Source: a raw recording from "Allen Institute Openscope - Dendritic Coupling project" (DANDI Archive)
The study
Awake head-fixed mice, free to run on a wheel, watch Gabor-patch sequences or natural movies whose learned patterns are violated in later sessions. A dual-beam two-photon mesoscope records two depths of visual cortex at once, to ask whether coupling between apical dendrites and cell bodies depends on how well input matches predictions.

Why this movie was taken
It is one excerpt of many recordings, not chosen for its content. Female mouse 655580 (Rbp4-Cre;Camk2a-tTA;Ai93, 109 days), anteromedial visual area; GCaMP6f in layer 5 pyramidal neurons, brighter when calcium rises with activity. Left: nominal depth 7 µm, aimed at apical dendrites. Right: 349 µm, aimed at cell bodies. Contrast is fixed but set separately per panel (gamma 0.7); a bright cell can ghost at the same spot in the other panel (crosstalk). Clip 0 to 50.12 s, 160 frames, about 0.32 s apart, each averaging 3 raw frames (9.5 Hz); motion-corrected and denoised by the authors, trimmed and shrunk. No scale; orientation may be rotated or mirrored. Gabor sequences run throughout (four 0.3 s images, 0.3 s blank, every 1.5 s); surprise sequences 7.8 to 10.5 s and 25.8 to 30.0 s. Mean running speed is 0 throughout.

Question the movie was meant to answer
How does calcium activity in each plane vary during regular and surprise sequences, and are the two planes related?

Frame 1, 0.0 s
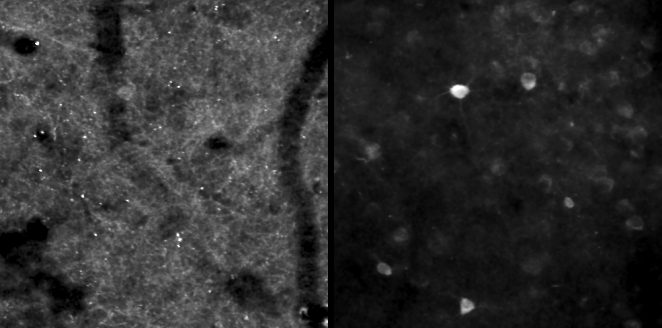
Layer 5 pyramidal neurons of the anteromedial visual area are being watched at their two ends. Each cell body sits deep in cortex and sends an apical dendrite up to a tuft in layer 1. Feedforward and local inputs largely reach the soma and basal dendrites, while the tuft receives much of the feedback from higher areas. In other work, coincident drive to both ends can trigger dendritic calcium spikes and burst firing. The experiment asks whether this coupling shifts when a learned Gabor sequence is violated.

In the superficial plane, fine GCaMP6f-filled processes form a dense felt dotted with bright puncta, probably dendrite cross-sections, spines or varicosities. Blood vessels carry no indicator and cut dark channels through it. The deep plane holds sparse somata, several with dim nuclei because GCaMP is mostly cytosolic. One soma, with thin neurites, far outshines the rest; its pale, round counterpart beside a vessel in the tuft plane matches its position and is probably crosstalk.

The mouse is stationary and regular sequences are running. Brightness differs strongly between somata, but one frame cannot separate active calcium from indicator level, cell health or focus, so this is only a baseline.

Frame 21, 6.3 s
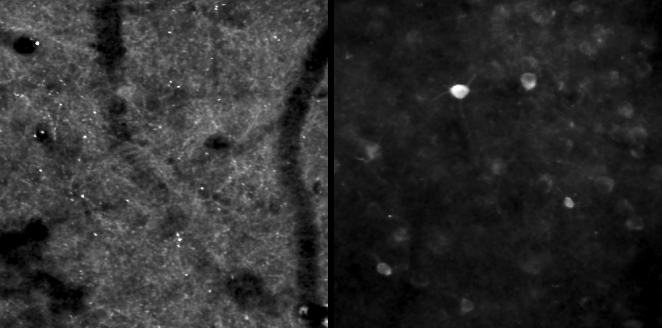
Individual layer 5 neurons fire sparsely and at different times while the familiar sequences run. The triangular soma was caught at the start in a calcium transient: it falls to a dim level within about 0.9 s and stays there, fitting GCaMP6f decay after a brief burst as calcium is pumped out. The small oval soma brightens later, by 2.2 s, then fades over the next couple of seconds. The brightest soma stays nearly constant, so its brightness more likely reflects high indicator level or chronically raised calcium than discrete bursts.

In the tuft plane, several thin dendrite segments across the central field appear by 2.8 s, peak together at 3.2 s and are gone by 4.1 s. This probably reflects one tuft, or a few, invaded by a dendritic calcium spike or back-propagating burst, rather than input to isolated spines. A small, blurred glow in the lower deep plane rises and falls in step with them and could be an out-of-focus parent soma. The oval soma was already bright by 2.2 s. No visible trunk joins either cell to these branches, so coupling remains unproven. All this activity precedes the first surprise.

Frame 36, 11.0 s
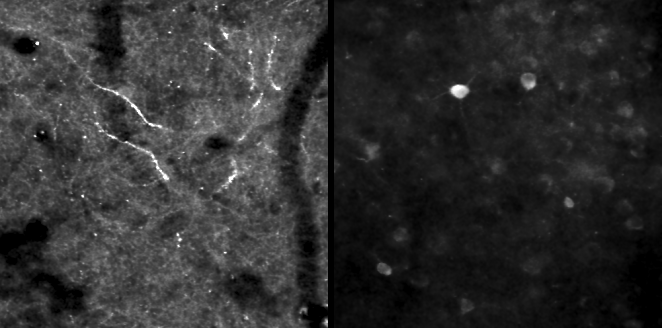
One tuft, or a few tufts firing together, produces two strong calcium events. Widely separated layer 1 branches are faintly lit at 9.1 s, bright together at 9.5 s and largely faded by 10.1 s; at 11.0 s nearly the same branches light up again, brighter and along more of their length. Such synchrony along whole branches fits a regenerative event, a dendritic calcium spike or back-propagating burst, opening voltage-gated calcium channels throughout the tuft. Two puncta that brighten at 8.8 s could be a local input or a branch crossing the plane.

The first event falls within the surprise block, but the larger one comes about 0.5 s after the last surprise image, as regular sequences resume. Their roughly 1.5 s spacing matches the sequence period, so stimulus locking is possible, though two events cannot establish it.

No sharply focused soma flashes with them; a soma at the field edge fired earlier, at about 7 s. A diffuse deep glow just above the oval soma, however, brightens at both 9.5 and 11.0 s. It may be the out-of-focus parent: in other layer 5 visual cortex neurons only 1.4% of tuft events lacked a somatic partner (PMC6974354). No trunk joins them.

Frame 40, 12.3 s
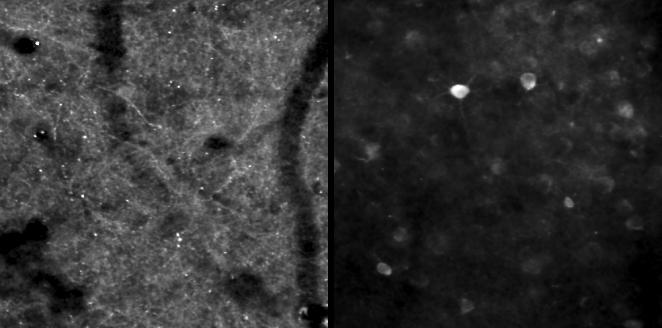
The tuft is recovering from its calcium event. All the lit branches are dimmer by 11.3 s and mostly back in the background felt by 11.7 s, leaving only thin, faint traces at 12.3 s. This shared decay supports one event, or tightly synchronized ones, that stopped everywhere at once. Calcium is probably being buffered and pumped out, and GCaMP6f's own unbinding helps set the visible rate. The deep glow above the oval soma stays high at 11.3 s and then sinks, slightly behind the branches, as a larger compartment would; its identity remains unproven.

By 12.3 s a different kind of activity is starting during the regular sequences. The whole layer 1 felt is brightening, by almost a tenth, without any new branch standing out, which suggests that many unresolved thin processes are becoming active. In the deep plane, a small spot toward the upper right brightens around 12.0 s and is stronger at 12.3 s; it could be the apical trunk of a deeper cell in cross-section. A rounded soma nearby brightens clearly at 12.3 s, too late to have driven the 11.0 s tuft event.

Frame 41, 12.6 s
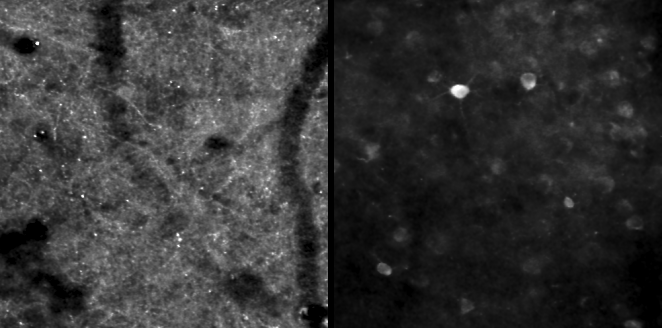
Calcium now rises across much of the imaged network at once while the familiar sequences continue. By 12.6 s the layer 1 felt as a whole is about a fifth brighter than at 12.0 s, most strongly near the large vessel, and the deep plane brightens with it. Because steady somata and vessels do not change in proportion and the rise is uneven, many fine dendrites, and perhaps axons, are probably weakly active together. Clusters of puncta stand out near the large vessel, but no continuous branch fires, so this is unlike the earlier single-tuft events.

In the deep plane the rounded soma and small spot that brightened at 12.3 s are already dimmer. A nearly invisible soma beside the brightest cell shows a clear cytoplasmic ring around its dark nucleus, and two or three others on the right also brighten. The overlap suggests shared input or a brief change in brain state.

If sequences kept their 1.5 s rhythm from 7.8 s, one began near 12.3 s, so a response to its first image is possible; a single coincidence cannot separate this from spontaneous activity. The strongly active tuft does not fire again at this interval, weakening the case for a response to every sequence.

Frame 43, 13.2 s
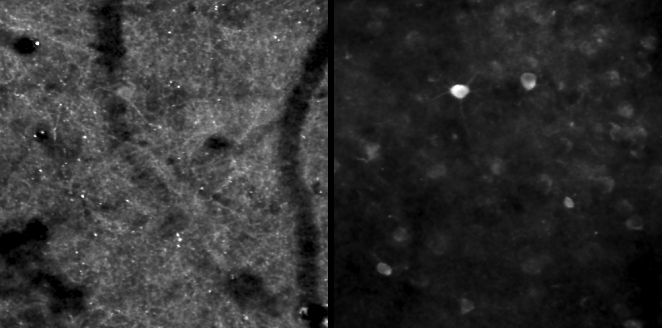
The network-wide calcium rise of the last note ends quickly in both planes. The layer 1 felt is already dimmer at 12.9 s and back to within about a tenth of its earlier level by 13.2 s. The puncta beside the large vessel follow: they are still lit at 12.9 s, when one compact spot in the lower cluster reaches its brightest, but nearly all have sunk into the felt by 13.2 s. Because they fade together with the surrounding felt, they are probably the brightest pieces of a population event, such as dendrites of several tufts crossing the plane, rather than independent spine inputs. The short lifetime fits a small calcium load that is quickly buffered and pumped out.

In the deep plane, the ring-shaped soma beside the brightest cell is fading by 13.2 s, as are the somata toward the right. By then a dim soma left of centre and a small spot below the brightest cell have brightened, so the neurons take part in sequence rather than as one synchronous group; the spot may be a dendrite in cross-section. Overlapping activity at both depths does not establish coupling, since no trunk links any soma to these puncta.

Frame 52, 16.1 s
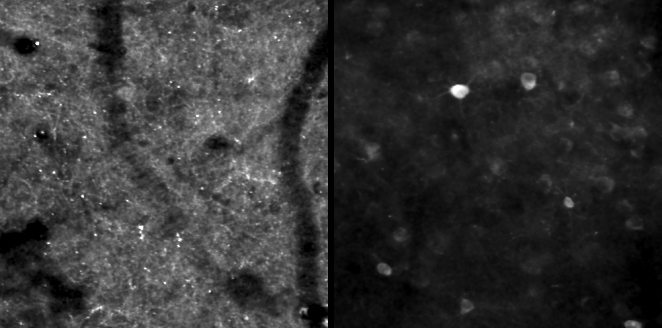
Layer 1 passes from near silence into a widespread calcium event during regular sequences, so such events do not require a surprise. The tuft plane is quiet until one thin branch lights alone at 14.8 to 15.1 s and fades by 15.8 s. A cluster of puncta and faint branches then brightens, and by 16.1 s separated segments across the plane are active, including a branch beside the large vessel. The felt between them rises as well, by about a fifth over its usual level, as it did near 12.6 s. The staggered start and the general rise suggest that many tufts joined within about 0.3 s, probably through shared input or a brief change in brain state.

In the deep plane, a soma cut by the field edge appears at 14.2 s, peaks near 14.5 s, dips by 15.1 s and peaks again near 15.8 s, so it fires at least two bursts. The first leads the tuft event by more than 1.5 s; the second overlaps its start, so this cell may share the same drive. The oval soma is also beginning to brighten by 16.1 s, but no trunk joins either cell to the active branches.

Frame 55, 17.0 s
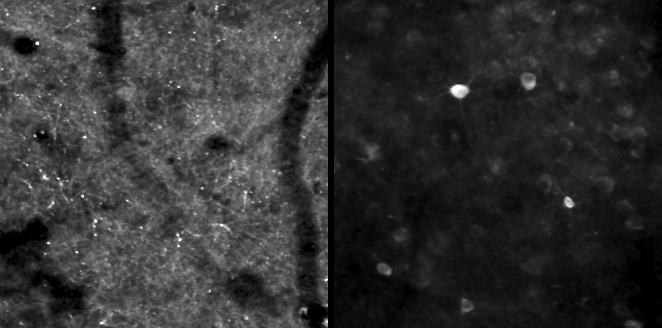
Activity in layer 1 passes from one set of branches to another while regular sequences continue. The puncta cluster and the branch beside the large vessel fade by 16.4 s, just as separate branches and a neighbouring column of puncta begin to light. These peak together at 16.7 s and are already dimmer at 17.0 s. One set decaying while another rises favours at least two tufts firing in succession. The surrounding felt peaks between them, near 16.4 s, and then subsides, so these tufts are the visible part of a broader wave of population activity. If the 1.5 s rhythm held, the second set began during a sequence's last image, whereas the events at 9.5 and 11.0 s came around sequence onset, so locking to one phase looks less likely.

In the deep plane, the edge soma dims as its firing probably subsides. The oval soma brightens clearly at 16.7 s and is brightest at 17.0 s. Its rise overlaps the second tuft event but continues as those branches fade. A bursting soma could show this lag, but so could an unrelated neuron sharing the same input.

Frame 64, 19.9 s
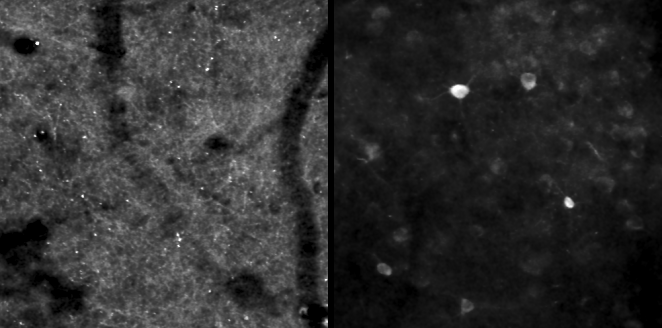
The triangular soma fires a strong burst during regular sequences without any tuft in view firing with it. By 17.7 s its calcium has soared and a lateral neurite, probably a basal dendrite, is lit; much of the signal is gone by 18.3 s and it is near baseline by 19.5 s. A faint patch at its matching position in the tuft plane at 17.7 s is probably crosstalk, not a dendritic response. Its own tuft may lie elsewhere, or the burst may not have reached it: in other layer 5 neurons around 40% of somatic transients fade before the distal tuft (PMC6974354).

Layer 1 undergoes another population rise soon after. One short branch is bright from 17.3 to 17.7 s, dims, then at 18.3 to 18.6 s it lights again with nearby puncta and several other segments in the lower half of the plane. The felt there brightens by about a fifth and is back near baseline by 19.5 s. The triangular soma shows no second rise, so it did not drive this wave.

The oval soma stays on a high plateau from 17.3 s to about 19 s and is still bright at 19.9 s, through and beyond that wave. Repeated firing is therefore likelier than one burst. A thin process in the deep plane also stands out by 19.9 s, probably a dendrite of an unseen cell.

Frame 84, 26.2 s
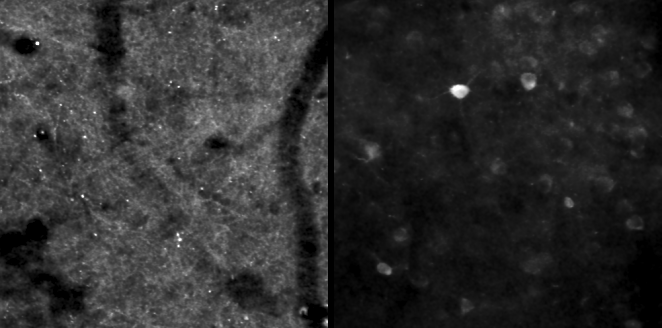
Layer 1 fires once more and then becomes quiet while layer 5 neurons fire one at a time through the last regular sequences. At 20.2 to 20.5 s separated segments light together, including the branch beside the large vessel that was active at 16.1 s, and they are nearly gone by 20.8 s. The return of that branch suggests one tuft firing again. The felt hardly changes this time, so this is closer to a single-tuft event than a population wave. No comparable event follows up to 26.2 s.

In the deep plane, the oval soma dims gradually, nearing its resting level by about 24 s. This is too slow for GCaMP6f decay after one burst, so its firing probably tapers off. The thin process peaks near 20.8 to 21.1 s and is gone by about 22 s without a visible parent. At 22.4 s the soma near the left edge brightens together with its neurites, peaking near 22.7 s, as expected if spikes back-propagate into proximal dendrites. A soma near the right edge brightens at 24.9 to 25.2 s, before the surprise block begins at 25.8 s, and is dim again by then.

A soma near the upper edge brightens at 25.8 s, as the block starts, but one brief rise is not evidence of a surprise response.

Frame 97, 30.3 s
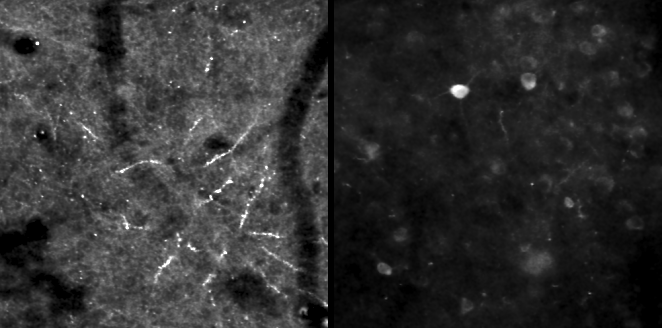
A very strong layer 1 calcium event ends an otherwise quiet surprise block. A few branch segments brighten slightly at 29.6 s; at 29.9 s a straight branch near the large vessel is already bright, and by 30.3 s many branches, arranged around a common territory, glow along much of their length. This suggests one tuft, or a few overlapping tufts, producing a regenerative dendritic event, with the early straight branch possibly belonging to another cell.

A diffuse deep glow beneath this territory brightens at the same time and is still climbing at 30.3 s. It lies apart from the glow above the oval soma that rose at 9.5 and 11.0 s and did not respond then, so different tufts seem to go with different deep glows, as expected of separate out-of-focus parents. No trunk joins them. Thin processes also light in the deep plane, perhaps oblique dendrites of the same cell; some could be crosstalk, but one below the brightest soma has no obvious tuft counterpart.

The main rise falls between 29.6 and 30.3 s, around the last surprise image and the following blank. Earlier surprise sequences in this block show no comparable event, so surprise need not be the cause. The in-focus somata stay mostly steady, apart from brief local brightenings and one upper-right soma that peaks near 29.9 s.

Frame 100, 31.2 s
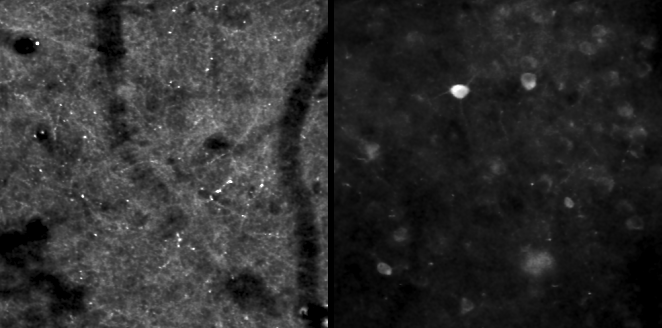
The layer 1 tuft is recovering from its calcium event, but its branches do not recover at one rate. Most stay bright through 30.6 s, drop steeply by 30.9 s and leave only faint traces by 31.2 s. The thin, straight branch toward the large vessel, which was bright before the others at 29.9 s, is already nearly gone at 30.6 s; leading in both rise and fall, it probably belongs to a second tuft. A short, thick segment near the centre and a nearby cluster of puncta remain bright at 31.2 s. A larger calcium load, or a lower surface-to-volume ratio that slows extrusion, could explain this.

In the deep plane, the thin processes fade alongside the tuft, but the diffuse glow keeps rising until about 30.9 s, some 0.6 s after the branches peak, and is still strong at 31.2 s. A large soma that fills and clears calcium more slowly than thin dendrites would behave this way, so this fits an out-of-focus parent, though continued firing or an unrelated cell would look similar. The upper-right soma dims after 29.9 s, consistent with a brief burst. Regular sequences have resumed, with no new branch event yet.

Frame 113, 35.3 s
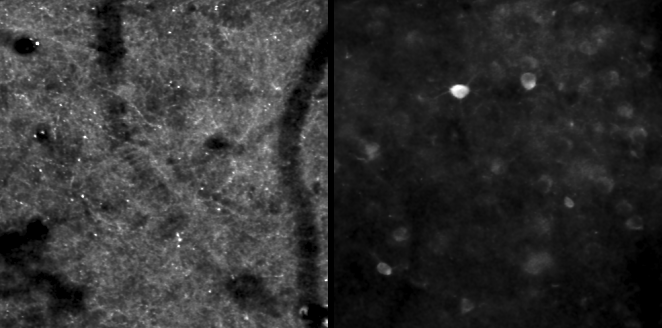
The layer 1 tuft finishes recovering, and no strong branch event follows while regular sequences run. The short, thick segment is clearly weaker by 31.8 s and mostly gone by 32.5 s, so its calcium cleared about a second or more after that of the thin branches; the puncta beside it fade on the same course. A separate column of puncta, bright since the start, is too bright on this display to reveal changes.

Weak activity then resumes. Near 33.4 s a spot beside the small dark vessel near the field's centre brightens and soon fades, and several deep somata and blurred glows rise briefly with it. By 35.3 s the layer 1 felt is about a tenth brighter, and the branch near the pale crosstalk patch, which has brightened slowly since about 34 s, reaches a small peak. That branch was among those that fired at 9.5 and 11.0 s, and the deep glow above the oval soma rises slightly at the same moment as it did then. This looks like a weak event of the same tuft within a mild population rise, though low-level firing or input cannot be told apart.

The lower diffuse glow weakens over several seconds and remains visible at 35.3 s. That outlasts ordinary GCaMP6f decay after one burst, so continued firing is likely if this is the parent soma of the 30.3 s tuft.

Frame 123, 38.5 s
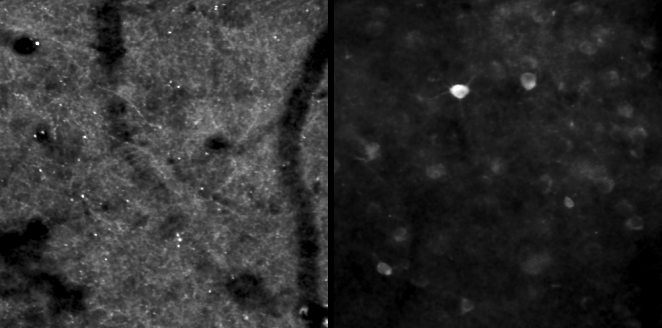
The tuft that fired at 9.5 and 11.0 s fires again during regular sequences. Nearly the same branches as at 11.0 s are near rest at 36.9 s, bright at 37.2 s and brightest at 37.5 s. They fade steeply by 37.8 s and are almost gone by 38.5 s, fitting a single regenerative event followed by rapid calcium clearance. If the 1.5 s rhythm held, it began late in a sequence rather than around its onset as before, so the same dendrites are not locked to one image.

The branch near the crosstalk patch belongs to this set. Its slow brightening beforehand resembles a faint rise of the same branches before 9.5 s, and may reflect low-level activity before the tuft fires, though focus drift could mimic it.

In the deep plane, the lower diffuse glow keeps fading through the event. The other glow, above the oval soma, roughly doubles from 36.9 to 37.8 s, peaking about 0.3 s after the branches. It has now risen with each firing of this tuft, which strengthens the case for an out-of-focus parent, though no trunk is seen. A soma left of centre appears only at 38.5 s, too late to have driven the tuft.

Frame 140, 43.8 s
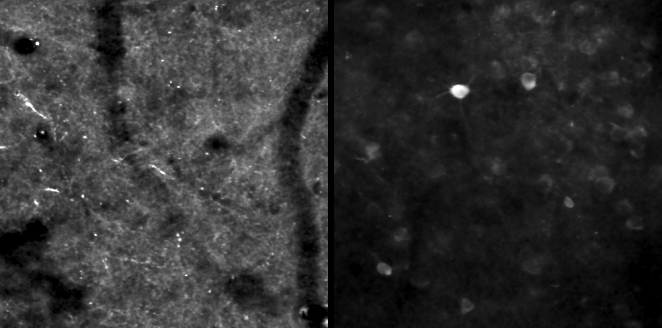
Layer 1 rests for about five seconds, then a different tuft, or a few tufts together, fires during regular sequences. No branch event appears up to 42.9 s, but by 43.8 s several separated segments shine at once: a long piece near the small left-hand vessel, others toward the left edge, and one near the centre. Their synchrony again fits a regenerative dendritic event. The longest segment had been a faint resting outline, so calcium rose in a dendrite already in focus. The branch beside the crosstalk patch, a strong participant at 37.5 s, stays faint, which argues for a different tuft. The felt has also begun to brighten slowly since 42.9 s, so the network may be growing more active around it.

In the deep plane, the soma left of centre is already dim by 39.4 s, consistent with a brief burst, and the lower diffuse glow keeps fading. A soma beside the brightest cell brightens at 41.6 s and is dim again by 42.2 s, well before the tuft event, so it is an unlikely driver. No soma or glow clearly rises with these branches; the parent probably lies outside this plane.

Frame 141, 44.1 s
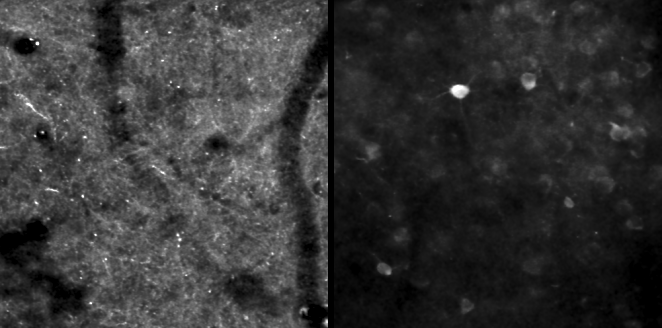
The layer 1 tuft is already recovering while a new rise of activity begins across the network. Between 43.8 and 44.1 s, the long segment near the small left-hand vessel, the short pieces below it and the central branch all dim together. This shared decline supports one brief event, or several tightly synchronized ones. Meanwhile the felt between them jumps by about a tenth in this single step, and other segments are starting to lighten, so many fine processes are becoming active just as that tuft fades.

In the deep plane, a soma near the right edge, only a dim patch at 43.8 s, brightens about threefold along with a short attached process, consistent with a burst whose spikes invade a proximal dendrite. Several other somata in the same half begin weaker rises. All follow the tuft's peak, so they probably did not drive that event. If the 1.5 s rhythm held, a regular sequence began near 43.8 s, so a shared image response is possible, but a spontaneous change of network state is equally plausible.

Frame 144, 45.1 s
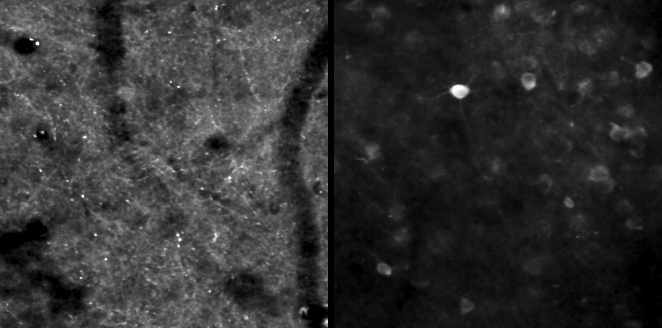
The network reaches its strongest joint activity of the clip so far, in both planes at once. At 44.4 s the layer 1 felt is nearly a quarter above its usual level, most strongly toward the large vessel, and the deep plane brightens by a similar amount. As the branches of 43.8 s fade, different segments light below the field's centre and toward the large vessel. At 44.8 s a thin branch near that vessel and a wavy central segment join them, and by 45.1 s nearly all are dimmer. The staggered onset fits several tufts recruited in succession within a population event like those near 12.6, 16.4 and 18.6 s. A compact spot beside the thin branch peaks at 44.4 s and has halved when the branch lights, so it is probably separate; a dendritic spike would cross a branch in milliseconds.

In the deep plane, the right-edge soma with the attached process peaks at 44.4 s. One above it, one near the upper edge and one between them peak at 44.8 s, and another toward the right is brighter by 45.1 s. Such clustering of normally independent cells suggests shared input or a brief change in network state during a regular sequence, but no trunk shows direct soma-to-tuft coupling.

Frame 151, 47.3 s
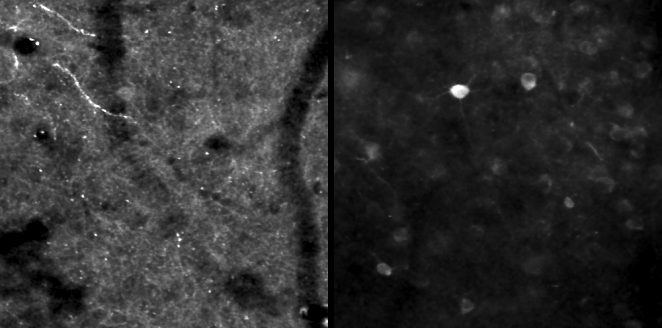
After one more weak population rise, a new layer 1 tuft, or a few overlapping ones, fires during regular sequences. The earlier branches sink into the felt by about 45.7 s, but the felt itself brightens again, by about a tenth over its usual level, near 46.0 s and then subsides. At 47.0 s a long branch near the left-hand vessels glows faintly along most of its length, and by 47.3 s it and nearby segments are intensely bright. With no visible front along the branch, this fits a regenerative event; the weak first frame may catch its onset or a smaller first burst.

In the deep plane, a broad haze beneath this territory, faint until 47.0 s, doubles by 47.3 s. It is too diffuse to be crosstalk from thin branches, so it may be an out-of-focus parent soma, though no trunk joins them. The right-edge somata have quietened, while others brighten briefly in turn: one at lower left near 45.4 s, one left of centre near 46.3 s and one below centre at 46.7 s. A thin deep process on the right, the same one seen near 20 s, also lights at 47.3 s; its parent is unseen. If the rhythm held, a sequence began near 46.8 s, so stimulus drive remains possible.

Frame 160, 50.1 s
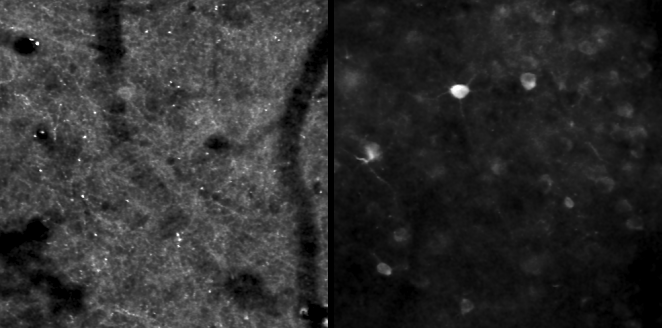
The recently active layer 1 tuft recovers, then its branches reactivate weakly while regular sequences continue. The long branch is mostly dark by 47.9 s, but it and the upper segment light again from 48.9 to 49.2 s and fade by 49.8 s. Seeing the same branches recur supports one tuft, or a consistently co-active group. The weaker signal may mean fewer spikes, or a peak missed between frames. If the 1.5 s rhythm held, the two events fall at different sequence phases, arguing against strict image locking. The haze beneath them peaks at 47.6 s, sinks, and returns to the same level at 49.2 s. Rising with both events, it is a good candidate for the parent, and its equal second peak suggests that somatic firing was no weaker although less calcium appeared in the tuft.

The deep soma near the left edge then bursts. Its neurites brighten by 49.2 s, and soma and processes peak together near 49.5 to 49.8 s, suggesting back-propagating spikes. Small puncta clusters in layer 1 light around then, but no trunk links them. Across this clip, tuft events occur with and without surprise, and soma–tuft coupling stays unproven.

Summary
Layer 5 pyramidal neurons receive largely feedforward and local input near the soma and much feedback in their layer 1 tufts. In other work, coincident drive can trigger dendritic calcium spikes and bursts. Here layer 1 showed two kinds of activity. In single-tuft events, separated branches lit together and largely faded within about a second, fitting regenerative calcium events in one or a few tufts: 3.2, 9.5, 11.0, 20.5, 30.3, 37.5, 43.8, 47.3 and, weakly, 49.2 s. The same branches fired at 9.5, 11.0 and 37.5 s, and another set at 47.3 and 49.2 s. In population waves, near 12.6, 16.1 to 17.0, 18.6 and 44.4 s and weakly at 35.3 and 46.0 s, the whole felt brightened by about 10 to 23%, usually with several branch sets.

Layer 5 somata fired sparsely and mostly at different times, except that several rose together near 12.6 and 44.4 s. The triangular soma burst just before or at the start and again near 17.7 s, recovering quickly each time. The oval soma stayed high from 17.3 to 19 s and dimmed only by about 24 s, so it probably fired repeatedly. The brightest soma barely changed, probably reflecting high indicator level or chronically raised calcium.

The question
The movie answers partly. It shows no clear surprise effect: average activity in surprise and regular periods does not differ beyond chance in either plane. Tuft events appear inside the first surprise block (9.5 s) and at the end of the second (30.3 s), but equally during regular sequences, and the tuft of 9.5 s also fired twice without surprise. No population wave fell in a surprise block, but two short blocks cannot show avoidance.

The planes are related at the population level: felt and deep-plane brightness rise and fall together (correlation 0.86), though scattered light or crosstalk may contribute. For single cells, three deep hazes each follow their own tuft, but no trunk links soma to tuft. In other layer 5 visual cortex neurons, only 1.4% of tuft events lacked a somatic partner, while around 40% of somatic transients faded before the distal tuft (PMC6974354). Unmatched events here therefore more likely mean partners out of view, or bursts that never reached the tuft, than uncoupling.

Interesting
1. Population waves brighten layer 1 felt and deep plane together, recruiting several tufts and somata. Similar joint rises occur in two other recordings from this mouse, one with natural movies, so they are not specific to Gabor surprises. Confidence is high that they occur, low for cause: shared feedback, an arousal change, or abnormal synchrony, reported in Rbp4-Cre;Camk2a-tTA;Ai93 mice with germline recombination (4 of 4) but not without (0 of 11; PMC5604087). Pupil tracking, field potentials and genotyping would test it.

2. Deep hazes pair with particular tufts: one above the oval soma at 9.5, 11.0 and 37.5 s, one below it at 30.3 s, and one at left at 47.3 and 49.2 s. Each peaks about 0.3 to 0.6 s after a strong branch event, as slower somatic calcium might. They are probably out-of-focus parents; confidence is moderate, since so few events could match by chance. A z-stack tracing trunks, or refocusing onto the haze, would test it.

3. The triangular soma recovers within about a second or two, whereas the oval soma stays raised for several. They may be different layer 5 types, or differ in firing or calcium buffering. The kinetic difference is clear; its cause is not. Projection labelling and simultaneous spike recording would separate these.

